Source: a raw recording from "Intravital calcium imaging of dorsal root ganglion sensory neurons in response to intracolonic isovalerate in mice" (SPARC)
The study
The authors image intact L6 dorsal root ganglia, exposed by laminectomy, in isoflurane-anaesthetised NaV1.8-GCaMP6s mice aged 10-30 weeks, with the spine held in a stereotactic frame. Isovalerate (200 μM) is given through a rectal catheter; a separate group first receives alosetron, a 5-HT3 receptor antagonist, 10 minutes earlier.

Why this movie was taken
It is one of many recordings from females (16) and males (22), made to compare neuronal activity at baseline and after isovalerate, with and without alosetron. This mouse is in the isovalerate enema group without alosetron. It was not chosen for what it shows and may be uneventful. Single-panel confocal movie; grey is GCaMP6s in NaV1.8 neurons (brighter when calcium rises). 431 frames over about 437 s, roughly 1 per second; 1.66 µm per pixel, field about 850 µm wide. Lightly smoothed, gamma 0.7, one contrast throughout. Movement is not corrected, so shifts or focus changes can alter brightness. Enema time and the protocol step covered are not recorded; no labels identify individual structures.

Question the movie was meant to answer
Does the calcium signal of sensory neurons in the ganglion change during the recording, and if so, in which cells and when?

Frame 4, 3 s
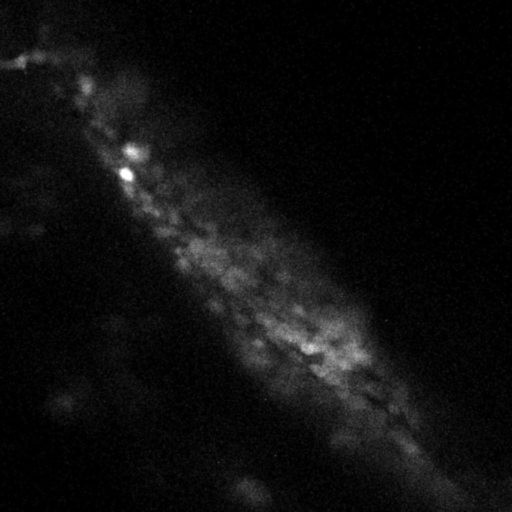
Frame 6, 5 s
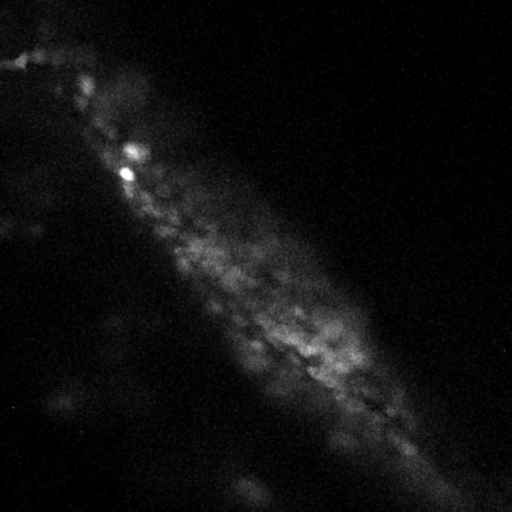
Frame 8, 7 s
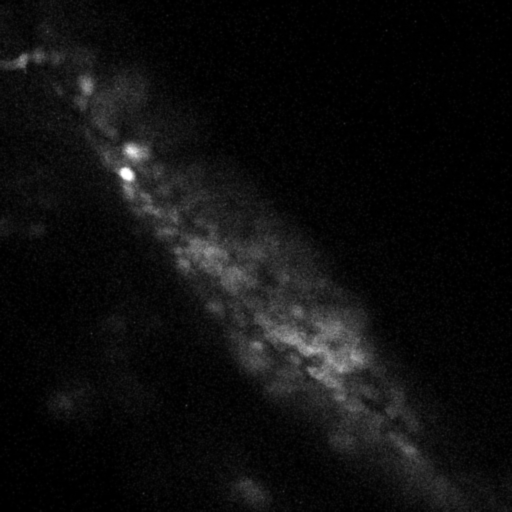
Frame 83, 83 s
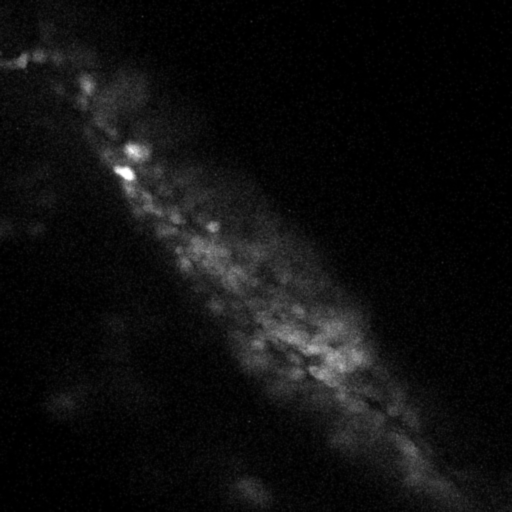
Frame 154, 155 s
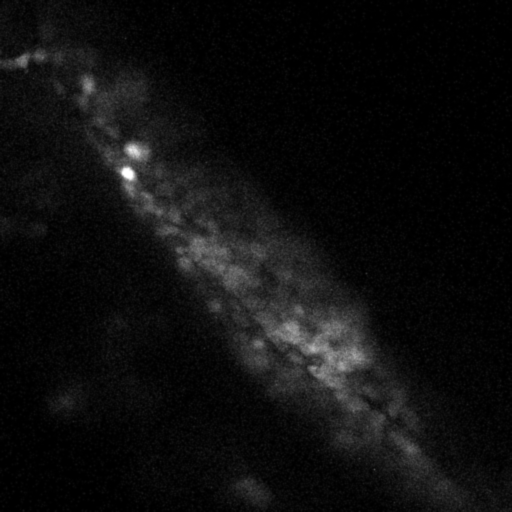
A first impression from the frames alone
Sensory neurons across the ganglion fire together in two waves about 10 s apart. Seen: about 18 cells rise at 75-79 s and about 16, some of them the same, at 83-90 s. The 87 s frame shows compact bright somata in the narrow end, middle ganglion, labelled patch, far side of the cleft and taper, and the kymograph shows paired transients across the cleft. No later moment matches it. Established: isovalerate acts through enterochromaffin serotonin on a small share of afferents. Inference: onsets within about 4 s in roughly half of all active sites look broad and abrupt for that route. They fit better a shared mechanical input such as infusion pressure, colonic or bladder contraction (L6 also serves bladder), or a limb or tail twitch. The two waves could be two pushes, two contractions, or one input reaching fast and slow afferents.

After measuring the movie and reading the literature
Scattered lower-spine sensory neurons fire in two waves
In one anaesthetised female mouse, 25 of 57 active spots, each probably one sensory neuron, scattered across a lower-spine ganglion lit up in two waves about ten seconds apart; the cause was not recorded, but a shared event in the body is the likeliest.

The cause of this event cannot be tested here: no pressures, muscle record, mouse video, enema time, vehicle movie or nerve section come with the file. What can be tested is whether the event is real, broad and repeated.

It is real. After registration, 25 of 57 active sites, each probably one neuron, start in one of two waves at frames 74-80 and 81-91; 7 join both. They span about 707 um, and up to 16 start within five frames against 9-10 at the 99th percentile of shuffles. Inverted traces give none in the event, background is flat, and the lower taper brightens with the cells. Raw, unregistered frames show it at 31 of 32 unmerged sites; the same sites give 0-13 in control windows. Averaging and surround subtraction therefore did not make it. Single-plane imaging could merge overlapping cells, and the decoded 8-bit frames clip pixels at five sites, so cell number and amplitude are approximate.

It is less singular than described. Participants co-start again in small groups, at most 6 of 25 (p=0.002), but non-participants also co-start above chance (p=0.004), and over all active sites the later maximum is not significant (p=0.11). I tested whether the waves mark two groups. Correlation outside the event is slightly higher within than between groups (difference 0.04, p=0.023), and the first-then-second order elsewhere is not significant (22 pairs against 9, p=0.054). Separate groups are a possibility, not a result.

Broad single events occur in three of five other movies: 38 of 135, 8 of 30 and 9 of 25 sites, the last in an alosetron-treated male. Two movies have none, and none of five has a second wave.

I favour a shared peripheral, probably mechanical, input (0.55), by inference: abrupt recruitment of scattered cells in a ganglion serving colon, bladder, pelvic floor, tail and limb. Serotonin-mediated isovalerate is less likely given 2.2% female responders reported in a review and the alosetron case, but is not excluded. Backfiring from a synchronous spinal cord fits nearly as well. Conduction delay cannot explain ten seconds (established knowledge).

The record reports drug and sex effects, not synchrony; the probable paper, Bayrer et al. 2023, could not be opened. The nearest opened papers are clustered firing in injured ganglia, adjacent and absent in sham, and scattered L6 responses to imposed colorectal distension ex vivo. What is left as new is one two-wave event in one mouse, without a known cause.

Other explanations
Some probabilities overlap with the main explanation. 
1. Infusion, catheter or perineal handling as the cause of the large event: fits abruptness and uniqueness of size; small recurrences need a second cause. 0.2, inside the 0.55. 
2. Limb or tail twitch: no unusual displacement at 74-90, but clamping could hide it. 0.1, inside the 0.55. 
3. Isovalerate via serotonin: 2.2% female responders according to a review and one event under alosetron speak against; unknown enema time prevents exclusion. 0.12. 
4. Central synchronisation with backfiring into afferents (dorsal root reflex): predicts scattered synchronous cells and recurrences just as well; not testable without root section. 0.17. 
5. Spread inside the ganglion through vessels or glia: reported clusters are adjacent cells and never occurred in uninjured sham mice; this surgery could injure. 0.06. 
6. Independent chance firing: shuffles p=0.001-0.002. Under 0.01. 
7. Motion, focus or processing artefact: inverted control 0, flat background, raw frames agree. 0.01. 
Unassigned: about 0.08. 
Fast versus slow axons given one instantaneous input is disfavoured: unmyelinated conduction over centimetres takes well under a second (established knowledge), and 7 sites fire in both waves. Fast- and slow-recruited afferents within one lasting contraction remain possible.

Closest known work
PMC12140901 (opened in passages) is the nearest: clustered co-firing of DRG neurons in vivo. Same: DRG neurons co-activate without an imposed stimulus. Differs: adjacent cells, nerve-injured ganglia, vessel-triggered, never in sham; here scattered cells, no deliberate nerve injury, stimulus state unknown. 
PMC6513768 (opened in passages): ex vivo L6 DRG imaging with colorectal distension and luminal flow. Same: mostly scattered L6 cells in functional classes under a shared mechanical drive. Differs: imposed and timed stimulus; the passages read show no unprompted two-wave event. 
PMC11017743 (opened in passages): spontaneous L4 DRG calcium activity in inflammation, mostly silenced by lidocaine on the nerve; says imaging allows coordinated firing to be studied. 
PMC13257258 (opened in passages): review of the source study. 
PMC9539274 (abstract only) and PMC12206439 (abstract only): synchronous dorsal horn activity and primary afferents; relevant to the central rival, no DRG soma imaging in the abstracts. 
Left as new: one two-wave event in an in vivo L6 ganglion (25 of 57 sites), with weak evidence of separable groups; no cause.

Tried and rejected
Rejected as cause: motion, focus, whole-field brightness, registration. 
Rejected methods: difference-map blob counts, where surround rings create false positives and matching negatives; first site detector, too insensitive at 38 sites. 
Rejected or weakened claims: fixed-lag replay, as order elsewhere is p=0.054 and the first post hoc p=0.03 rested on 4 vs 4. In five later episodes, wave-1 sites of 14 / wave-2-only sites of 11 / non-participants of 32 were 6/0/2, 4/4/4, 4/0/3, 3/1/2, 4/3/2: only one has wave-2-only cells following. Those episodes were picked after seeing the data. 
Not unique: non-participants co-start too (max 8, p=0.004). 
Other movies: event participants do not recur together in 4-8-148 (p=0.93); do in 9-6e (p=0.002); mixed in 8-1-197 (max p=0.07, variance p=0.002). Two waves in 0 of 5.

